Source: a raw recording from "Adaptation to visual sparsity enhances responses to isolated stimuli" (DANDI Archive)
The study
The authors image genetically targeted neurons of the motion-vision pathways in the optic lobe of living, head-fixed Drosophila by two-photon microscopy while the fly views light and dark patterns. They ask how these neurons adapt to stimulus sparsity, that is, whether contrast changes are rare and isolated or dense. The optic lobe is built of repeating columns, neighbouring columns serving neighbouring points of the visual field.

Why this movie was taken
It is one of many recordings from different flies and cell types, not chosen for what it shows, and may be uneventful. Mi1 neurons (ON-pathway medulla cells) in a female, 2-7 days old, express the voltage sensor ArcLight (slightly dimmer = depolarised; listed genotype +;+;ArcLD_R19F01). Top: fluorescence. Bottom: change from each pixel's median in the clip (grey none, white brighter, black dimmer). One optical plane; first minute (0-59.62 s) of 15 min; 156 frames, each averaging 5 raw frames (about 0.38 s at the stated 13 frames/s; the file also carries a rate of 3). Background subtracted and images smoothed, the bottom more strongly; no motion or bleaching correction was added to the authors' alignment. Speckle is photon noise; paired black and white edges may be tissue motion; faint stripes may be stray stimulus light. Stimulus identity and times, scale and orientation are not recorded.

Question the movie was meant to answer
Do Mi1 voltage signals change during visual stimulation, and where, when and in which direction?

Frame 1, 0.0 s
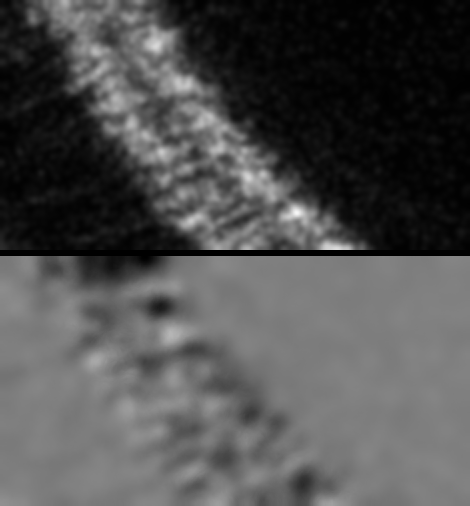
The tissue is a population of Mi1 neurons in the medulla, with about one cell per column, so that neighbouring cells sample neighbouring points in visual space. From other work, L1 hyperpolarises to light and releases less glutamate. Mi1 depolarises to brightening and passes cholinergic signals to T4, the first direction-selective ON cells. The sign change needs glutamate-gated chloride channels, but not only those on Mi1 itself: GABA-gated channels in parallel circuits contribute too (PMC6845231). Mi1 arborises mainly in layers M1, M5 and M9-10, joined by a thin neurite. ArcLight sits in the membrane and dims with depolarisation, so an ON response should appear as brief darkening, repeated across columns the stimulus reaches. The experiment asks how such responses depend on whether contrast changes are rare or dense.

Here the arbors form two brighter strata joined by a dimmer zone with fine cross-striations, probably the neurites linking two arbor layers; which layers these are cannot be told without orientation. In the change map most of the band is darker than its median, with only a few paler patches. This one-signed dimming alone could be depolarisation. However, the arbor pattern also sits off its usual position, the dark spot in one stratum lies near a pale one, and the dark strip ends at the field edge. Tissue displacement or a focus offset is therefore likelier, though this frame cannot exclude voltage.

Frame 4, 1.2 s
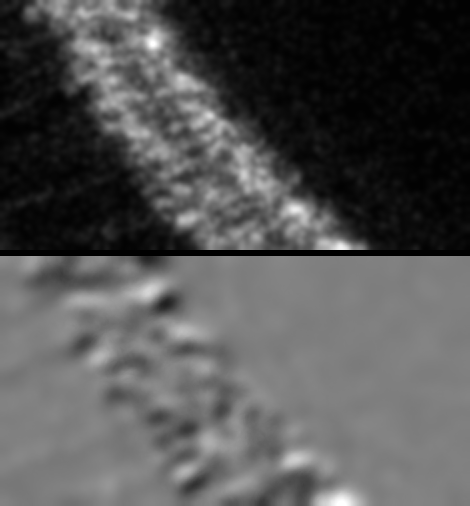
The Mi1 arbors mainly shift slightly in place over this second, and no voltage response common to the columns emerges. The brightest arbor knots in both strata now carry pale-and-dark edges, mostly with the pale side facing the same way, and the knots themselves sit slightly displaced that way. A whole-tissue shift does this, whereas depolarisation would dim each arbor where it lies. This strengthens the earlier displacement reading, and the fading dark strip and the arbor brightening at the opposite field edge fit it too. The head is fixed but the brain is not rigid, so muscle or haemolymph movement is a probable cause.

Part of one stratum's outer margin darkened briefly at about 0.4 s and had largely recovered by 0.8 s. A short local depolarisation is possible, but one unrepeated dip along a tissue border during movement is weak evidence. Averaging over 0.38 s would also dilute fast responses, so small ones are not excluded.

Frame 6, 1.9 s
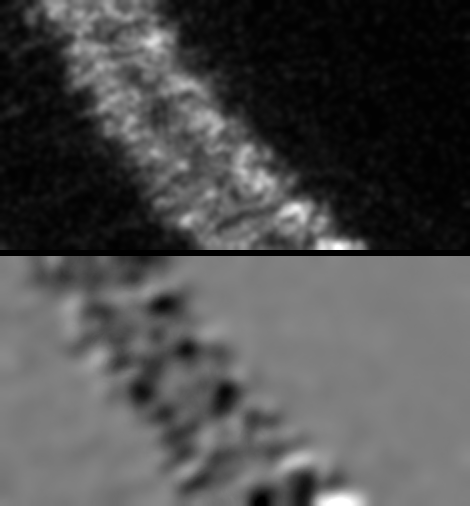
The Mi1 arbors now show more dimming than brightening, but the tissue probably is still moving, perhaps partly out of the imaging plane, rather than depolarising together. By 1.5 s compact dark spots deepen in both strata, and by 1.9 s several stand out, with weaker pale partners than before. Sideways displacement alone explains such unpaired spots less well. Movement in depth could produce them by carrying individual arbors out of focus, and the arbors themselves look different: a bright knot spreads into a hooked shape and a dark gap opens beside it. Voltage changes ArcLight brightness but should not redraw an arbor's outline.

Depolarisation of a few columns remains possible, since some spots persist across both frames and dimming is the expected sign. However, the spots do not clearly line up between strata, as linked arbors of the same cells might, and the field-edge arbor stays bright. A return of the same spots without shape change would favour voltage.

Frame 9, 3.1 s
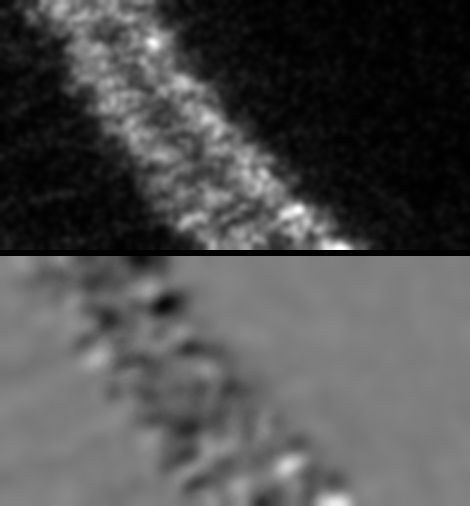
The Mi1 arbors begin to recover their usual appearance over this second, but the tissue has not yet returned to place, and no new shared depolarisation can be separated from that offset. The strongest isolated dark spots of 1.9 s have largely faded by 2.3 s, while the hooked arbor closes back into a compact knot. Recovery of shape and spots together favours tissue slipping briefly through the focal plane. A depolarisation lasting a few hundred milliseconds could also have faded this fast, so voltage in those few columns is not excluded, but the spots do not return clearly at 3.1 s.

One dark spot in the brighter stratum lasts throughout, weakening at 2.7 s and deepening again at 3.1 s. It keeps a pale partner beside it, next to a bright arbor knot, so it probably marks a knot still sitting off its median position rather than a sustained response. The field-edge arbor also stays bright, though less so. About three quarters of the band remains darker than its median, by about 7% on average, only a little less than at 1.9 s. Bleaching would instead leave early frames brighter, so the remaining offset in position or focus is likelier than a steady depolarisation.

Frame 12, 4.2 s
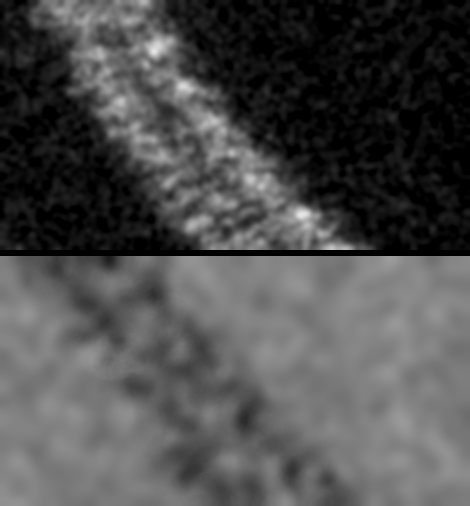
The Mi1 population now probably shows its first shared depolarisation. At 4.2 s ArcLight dims along almost the whole band, in both strata and the zone between them, to about 12% below its median, from about 6 to 7% below just before. Earlier changes mixed pale and dark patches; this one has nearly one sign throughout, the sign expected for depolarisation.

The dimming follows a rise in light outside the tissue, which starts partway through the 3.8 s frame and fills the field by 4.2 s. This is probably stray light from a brightening screen. If so, photoreceptors and L1 would relieve Mi1 of inhibition within tens of milliseconds, fitting this delay. Added light alone would brighten the arbors, and the dimming remains when the tissue is compared with the field beside it, so background subtraction is a weak explanation.

The arbors also move: between 3.1 and 4.2 s the knots return to their usual position, and the long-lived dark spot and bright field-edge arbor fade with them. Pairs of pale and dark edges therefore almost vanish just as the shared dimming appears, which argues against displacement as its cause. One event during a change of position still needs to repeat with the light.

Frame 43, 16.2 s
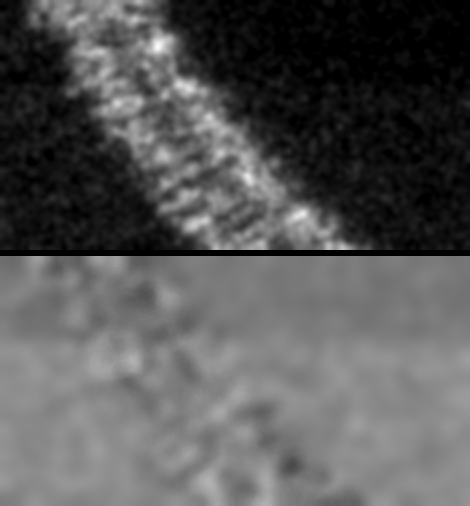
The Mi1 population now shows a voltage swing tied to the light: ArcLight dims at light onset, partly recovers while light continues, then brightens in darkness. The stray light returns at about 8.1, 12.3 and 16.2 s, a cycle of about 4.1 s with roughly equal light and dark halves.

The dimming of 4.2 s had already halved by 4.6 s. It recurs at 8.5 s and 12.3 s, each time about 5 to 6% below the median and largely gone in the next frame. The 8.5 s event is less secure because the tissue shifts sideways then, giving strong pale-dark pairs, and at 12.3 s light arrives partway through the frame. Still, three onsets giving the same sign fit a transient ON depolarisation better than chance movement. Calcium in Mi1 likewise rises transiently at light onset before settling to a plateau (PMC6845231).

In darkness the opposite change grows from weak at 6.5 s to about 5% above the median at 10.4 s and 6% at 14.6 to 15.0 s, in both strata. Darkening should depolarise L1, whose glutamate release hyperpolarises Mi1. Each time the brightening fades before light returns, to about 3% by 15.8 s, while the background stays steady. This is probably adaptation or relaxation of the L1-Mi1 circuit.

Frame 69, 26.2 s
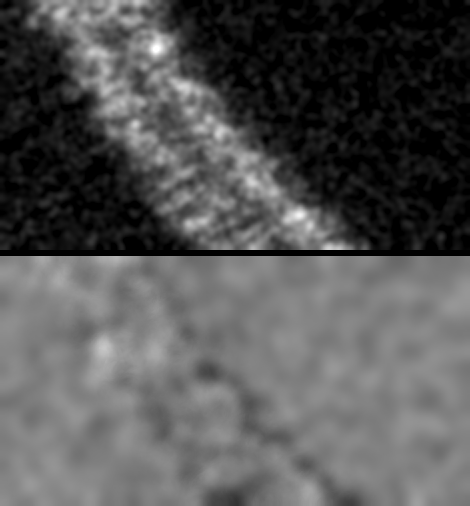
The Mi1 population repeats both halves of its swing with the light, which strengthens the case for a voltage response. At each light onset ArcLight dims for about one frame: at 16.5 s in both strata, only weakly at 20.4 s, and again at 24.6 s, where compact dark spots stand out mainly in the stratum with the brightest knots. By 25.0 s the dimming has gone although the light remains, so a steady background error explains it poorly, and the arbors hold their position to well under a column. A brief shared ON depolarisation is the best reading, varying in size between cycles; averaging each 0.38 s frame would dilute a fast peak.

In darkness ArcLight brightens across both strata as soon as the field is dark, at 18.5 s and 22.7 s, to about 6% above the median, then falls to about 2 to 3% before light returns. This is the expected hyperpolarisation as L1 resumes inhibiting Mi1, followed by adaptation or relaxation.

By 26.2 s the arbors are mixed pale and dark. The thin dark line along one outer margin probably marks a small inward tissue shift. The pale patch near one end persists through light and darkness, so it is a steady offset from the clip's median rather than a contrast response.

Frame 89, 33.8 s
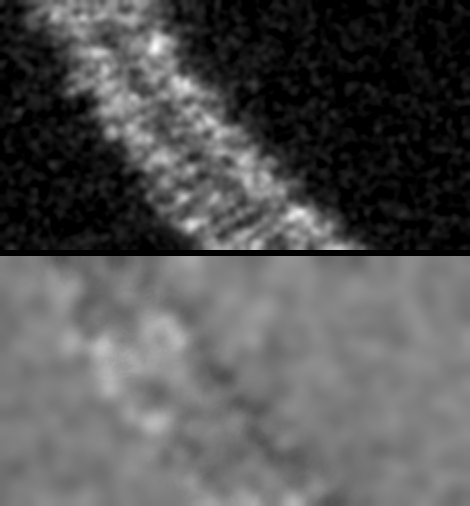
The Mi1 population goes through the same sequence twice more, so both the dark-phase hyperpolarisation and the brief ON depolarisation now recur reliably. After stray light disappears, ArcLight is about 5 to 6% brighter across both strata at 26.9 s and 30.8 s, then fades to about 1% by 32.3 s while the background stays steady. The fade recurs with the stimulus cycle, so chance movement is a poorer explanation than adaptation, as inhibition driven by L1 probably weakens after its initial peak.

When light returns, ArcLight dims at 28.8 s and again at 32.7 s, the second time by about 6% below the median. At 32.7 s the dimming is deepest in the stratum with the brightest knots but reaches both strata and the length of the band, and it has almost gone by 33.1 s in unchanged light. The margin-following dark line may include a small tissue shift, but the same sign at nearly every onset favours voltage.

In darkness, faint thin processes appear outside the other stratum. They may be cell-body fibres, or axons heading to deeper layers. By 33.8 s the arbors resemble their 26.2 s state, with the steadily pale region near one end unchanged.

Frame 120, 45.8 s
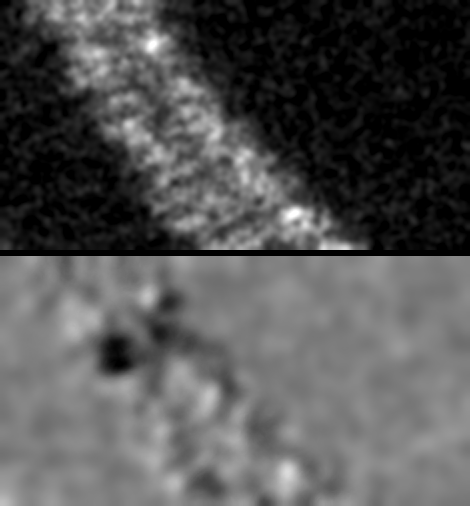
A few neighbouring Mi1 columns dim and stay dim, a new local change on top of the light cycle. They begin to darken at about 40.0 s, in darkness, and reach their full depth over about 2 s, losing roughly a third of their fluorescence. One compact dark spot sits in each stratum, and the pair lies roughly along the cross-striations, so the spots could belong to the same cells. The start in darkness, when Mi1 is otherwise brighter, and the persistence through light and dark are unlike a contrast response.

The whole band also begins to sit sideways of its earlier position from about 38.5 s, just before the spots appear, and its arbor pattern changes. The fluorescence image shows a notch in one stratum. Tissue leaving the focal plane, or a shadow from something moving above it, is therefore likelier than sustained depolarisation. The earlier pale patch lay in these same columns; because they are dim for the last third of the clip, their median is low, which would make their normal brightness look pale. That patch need not mean an earlier change in focus.

Elsewhere the cycle continues. ArcLight dims along the whole band at 36.9 s, at light onset, and has recovered by 37.3 s. It dims again at 41.2 s and most strongly at 45.0 s. It brightens in darkness at 35.0, 39.2 and 43.1 s and fades each time. A shared transient ON depolarisation is now well supported.

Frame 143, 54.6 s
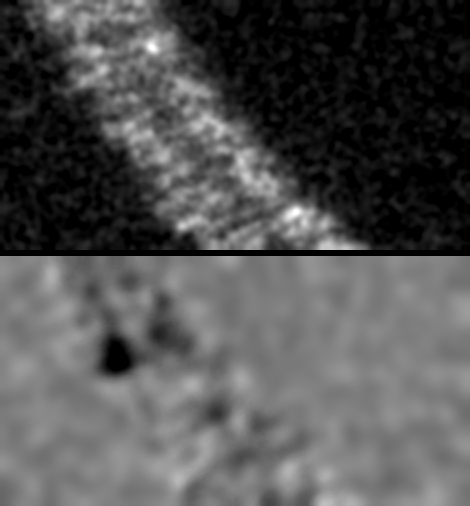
The small group of dimmed Mi1 columns stays dim while the wider population keeps following the light. The paired dark spots, one in each stratum, are present in every frame here, light or dark. The band remains slightly displaced along its whole length, by a similar amount near and far from the pair, so sideways shift alone cannot explain so local a loss. A local change in focus or something shadowing those columns is likelier than unbroken depolarisation.

The pair still follows the population's rhythm: both spots are on average shallower in darkness and deeper in light, for example at 51.5 s against 53.1 s. Depolarised cells or cells about to fail might lose this swing, so it fits living, responding Mi1 seen through a local loss of signal, although blur from brighter neighbours could contribute.

Elsewhere, ArcLight dims along the band at 49.2 s and 53.1 s, the onset of light, by about 7 to 8% below the median, and recovers to roughly half that in the next frame. These are further brief ON depolarisations. In darkness it brightens only weakly at 47.3 to 48.1 s, then more at 51.2 to 51.5 s, fading by 51.9 to 52.7 s, again fitting hyperpolarisation that partly adapts. The weaker brightening may reflect the tissue's altered position rather than a smaller response.

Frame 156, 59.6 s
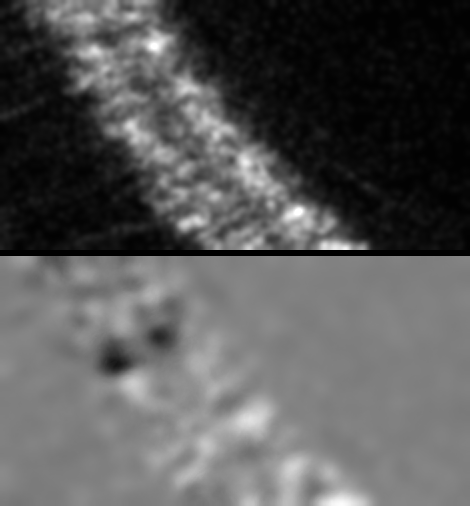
The Mi1 population completes another full swing and begins a last dark phase. ArcLight is paler across much of both strata at 55.4 s, once the stray light has gone, then falls back below its median by 56.5 s while the field is still dark. This fits renewed L1 inhibition hyperpolarising Mi1, followed by adaptation or relaxation. At light onset, at 57.3 s, the whole length of the band dims by about 9% below the median and recovers to about 1% by 57.7 s in unchanged light, a clear transient ON depolarisation. A smaller dimming then develops through 58.9 s before darkness brightens the arbors again at 59.2 to 59.6 s.

Pale streaks follow the cross-striations between strata, as a change shared along the neurites of individual columns would, though the band's sideways displacement could also draw such streaks. At 59.6 s the brightening is strongest toward one end, but at 59.2 s it was more even, so this is weak evidence for uneven visual drive.

The dimmed columns persist, and their pair keeps the light rhythm: both spots are shallower in darkness at 55.4 s and deepest at the light onset of 57.3 s. They are at their shallowest at 59.2 to 59.6 s, perhaps a first sign of recovery. A local focus change or shadow remains likelier than depolarisation.

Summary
Mi1 neurons carry brightness signals through each medulla column. In other work, light hyperpolarises L1, reducing its glutamate release, and Mi1 depolarises and excites T4; glutamate-gated and GABA-gated inhibition both shape this sign change (PMC6845231). Darkness reverses it. ArcLight dims with depolarisation.

During the first 3 s the arbors shifted, perhaps partly through the focal plane, leaving the band mostly darker than its median (0.0 and 3.1 s). From about 4 s, stray light probably from the screen came and went every 4.1 s, about half of each cycle lit. At nearly every onset ArcLight dimmed across both strata for about one frame, then partly recovered in unchanged light (for example 4.2, 16.5, 24.6, 32.7, 36.9, 45.0, 49.2 and 57.3 s). In darkness it brightened in both strata (for example 10.4, 15.0, 22.7, 30.8, 39.2, 51.2 and 59.2 s) and faded before light returned. From about 38.5 s the band sat slightly sideways, and from about 40 s a few neighbouring columns dimmed over 2 s and stayed dim to the end.

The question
Yes, Mi1 signals change with the stimulus, although no stimulus record confirms its timing. Light onset brings a brief dimming, to about 5% below the clip's median on average, along the whole band and deepest in the stratum with the brightest knots; the sign fits a transient ON depolarisation. It was weakest at 20.4 s. Darkness brings a brightening that peaks about 4% above the median on average and then declines, fitting hyperpolarisation that partly adapts.

Both changes recur with the cycle, while tissue shifts do not follow it. The onset dimming disappears while the background stays the same, and the dark fade occurs with no stray light, so neither is easily a subtraction error. Light arriving partway through a frame, and averaging over 0.38 s, leave true size and speed uncertain. The dimming at 4.2 and 8.5 s overlaps movement and is individually less secure. The lasting dark pair is probably not a contrast response. The movie cannot show how sparsity changes responses, because stimulus identity is unknown.

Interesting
1. A small group of columns loses roughly a third of its fluorescence from about 40 s, in both strata, just after the whole band shifts. The pair still deepens in light and lightens in darkness, so the cells probably still respond. A local focus change or shadow seems likeliest; damage or lasting depolarisation is less likely. A z-stack, a second voltage-insensitive membrane label and the remaining 14 minutes would separate these. Moderately sure it is not voltage.

2. Both responses relax within about a second: the ON dimming within roughly one frame, the dark brightening more slowly. Mi1 or its inputs may therefore adapt at different speeds to the two signs. Faster imaging, longer light and dark steps and L1 glutamate imaging would test this. Moderate confidence in the time courses, low in the cause.

3. Faint processes lie outside both strata at 59.6 s. If one set is cell-body fibres and the other axons continuing deeper, the strata could be M1 and M5, with M9-10 beyond the field. This is a guess; sparse labelling or a layer marker would settle it. Comparing layers could then show whether the stronger onset dimming in one stratum is a real difference within each cell.

